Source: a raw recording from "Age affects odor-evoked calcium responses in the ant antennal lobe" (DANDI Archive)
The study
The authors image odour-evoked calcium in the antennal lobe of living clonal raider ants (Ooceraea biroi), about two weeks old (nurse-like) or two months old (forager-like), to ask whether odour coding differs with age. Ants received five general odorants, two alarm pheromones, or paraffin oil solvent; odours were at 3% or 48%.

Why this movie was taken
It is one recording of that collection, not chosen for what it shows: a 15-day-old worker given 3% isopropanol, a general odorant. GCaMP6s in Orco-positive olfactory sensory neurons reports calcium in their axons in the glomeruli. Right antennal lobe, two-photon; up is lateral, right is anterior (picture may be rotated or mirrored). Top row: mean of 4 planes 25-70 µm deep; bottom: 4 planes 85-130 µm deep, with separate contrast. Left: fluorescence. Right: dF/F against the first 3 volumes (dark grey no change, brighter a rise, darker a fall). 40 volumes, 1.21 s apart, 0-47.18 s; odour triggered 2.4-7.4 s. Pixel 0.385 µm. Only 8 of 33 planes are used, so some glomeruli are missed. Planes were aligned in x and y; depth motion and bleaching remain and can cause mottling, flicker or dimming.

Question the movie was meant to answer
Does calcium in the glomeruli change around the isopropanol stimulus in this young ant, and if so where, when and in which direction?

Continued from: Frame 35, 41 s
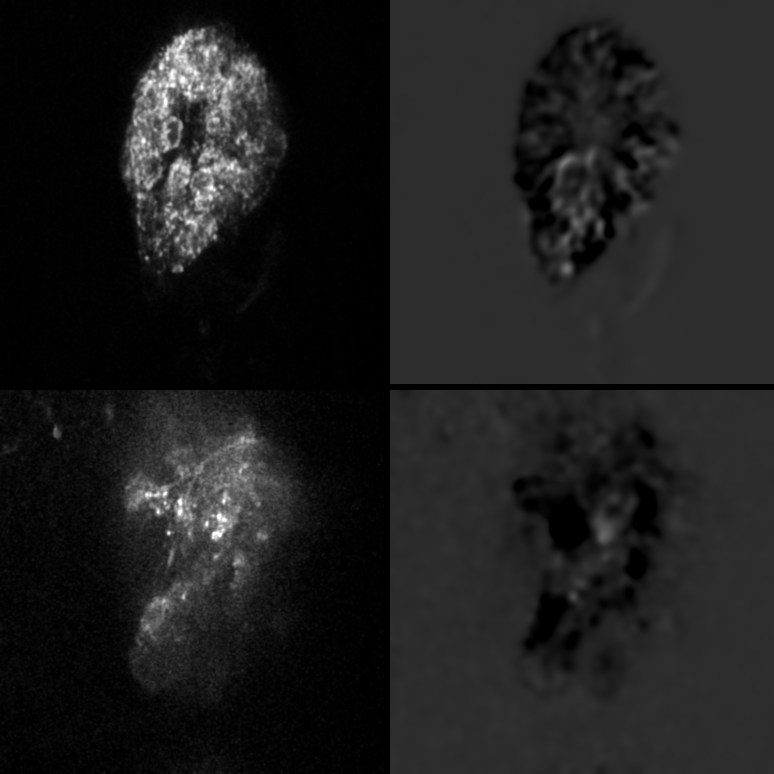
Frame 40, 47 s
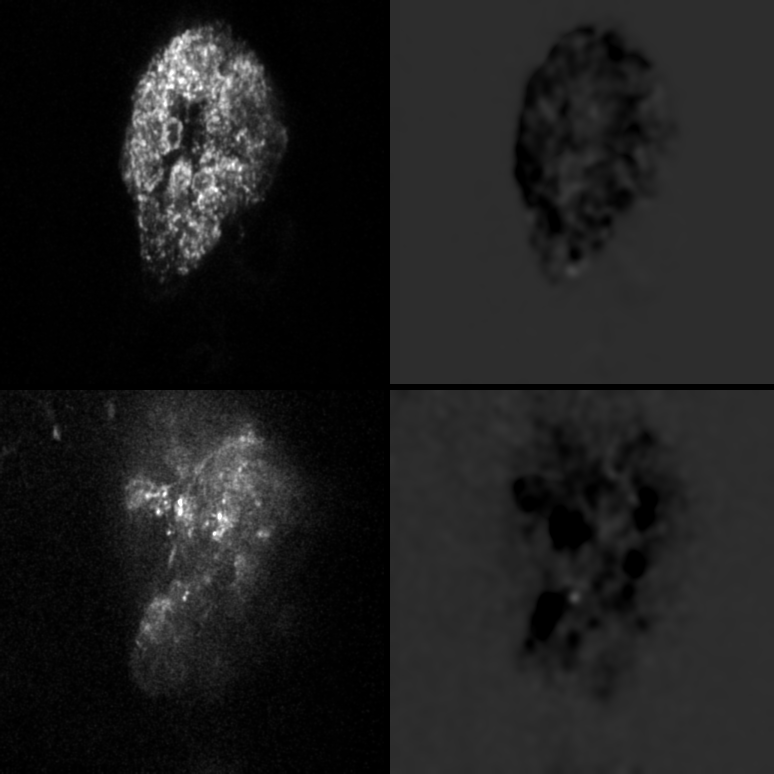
The antennal lobe holds its displaced position from 41 to 45 s, then shifts again as the recording ends, about 40 s after the isopropanol trigger ended. The streaked shallow pattern persists before easing at 45 s. At 46 s the faint strand beyond the medial edge disappears and the pattern changes, and by 47 s the shallow glomeruli are only mildly dim, most along the posterior rim. The anterior deep spots stay raised through 45 s, weaken at 46 s and are near baseline at 47 s. Their rise and fall with lobe position fits displacement better than OSN firing.

The posterior clusters stay about 50% down through this shift, and a medial group and compact groups on the anterior rim about 30-40% down. The posterior knob is only about 20% down, no more than the deep lobe as a whole. Compared with earlier volumes in a similar lobe position, the posterior clusters and the medial group have lost about 30% and the anterior group under 10%, so the loss is local and lasting. Falling terminal calcium, uneven bleaching or residual tilt could cause it, and its timing does not link it to odour.

Overall, the sampled glomeruli show no convincing isopropanol response in either direction. Movement could hide a weak response, and unsampled glomeruli may have responded.

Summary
Olfactory sensory neurons (OSNs) send axons from the antenna to glomeruli, where axons sharing a receptor generally converge. Odour-driven spikes let calcium into their terminals and brighten GCaMP6s, while inhibition can dim it. At rest (0 s), terminals already filled the shallow glomeruli and formed sparser deep clusters.

During the trigger, a few deep groups rose by about 10-30% at 4-7 s. They vanished together at 8 s, rose again at 13 s, and the anterior spots rose once more at 41-45 s. Each return came with a similar shallow pattern, so these rises follow lobe position. The lobe alternated between two displaced positions, one at 5, 7, 13-18 and 41-45 s, the other at 10, 12, 19-29 and 38-39 s, most strongly at 22 s. Beneath this, fluorescence fell slowly, by about 13% in the shallow and 19% in the deep lobe at 47 s. The deep posterior clusters fell far more, to about half, and did not recover when the lobe moved back.

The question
The movie answers this partly. dF/F changes around the isopropanol trigger, but no sampled glomerulus shows a convincing calcium response in either direction. The best candidate increases, the deep patch lateral to the coarse clusters and the anterior group (4-7 s), are small, disappear at 8 s and return with lobe position. The lateral patch also rises at 4 s in this ant's other isopropanol trial and its 3-hexanone trial. A true response looks different: with 3-hexanone this ant's deep terminals rose from about 4 s after the trigger, more than doubled by 10-12 s and stayed raised to the end. Another young ant given 3% isopropanol reached about +75% at 12 s in its most responsive deep terminals. Here the region that answered 3-hexanone stayed 6-9% below baseline from 8 to 16 s, and this ant's other isopropanol trial also showed no such rise there.

The best candidate decrease, in the posterior clusters, begins by 2.4 s, about as the trigger starts and before 3-hexanone acted in this ant, and continues to the end. It cannot be tied to odour. A weak response could be hidden by movement or lie in unsampled glomeruli. Without a matched solvent trial, these recordings cannot show that this ant failed to detect 3% isopropanol.

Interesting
1. The deep posterior clusters lose about half their fluorescence, with a time constant near 35 s. Between volumes with similar lobe positions they and a medial group lose about 30%, the anterior group under 10%. In this ant's other isopropanol trial the posterior clusters lost only about 12% by 30-40 s. Reversible movement therefore explains the loss poorly (moderate confidence). Raised calcium may have been decaying from earlier activity, or bleaching may be uneven (low confidence for either). A calcium-insensitive red marker in the same OSNs, imaged without odour, would separate these.

2. Some shallow glomeruli appear as rings, most lastingly the one beside the central gap's posterior side, whose centre nearly fills at 22 s and is hollow again by 30 s. In honeybee workers stained OSN branches lie mainly in the outer region of glomeruli (PMC4148592); a similar OSN shell around other neurites is a guess here. High-resolution stacks with membrane-labelled OSNs, a synaptic marker and filled projection neurons would test it.

3. The lobe returns repeatedly to two displaced positions, and patterns closely resembling both appear in this ant's other isopropanol trial, including one as early as 4 s. One-way drift would not do this. Muscle or haemolymph movements may displace the brain, perhaps in reaction to the trigger (moderate confidence for movement, low for cause). Faster imaging with simultaneous video of antennae and mouthparts could identify the source, since 1.21 s sampling may miss its rhythm.

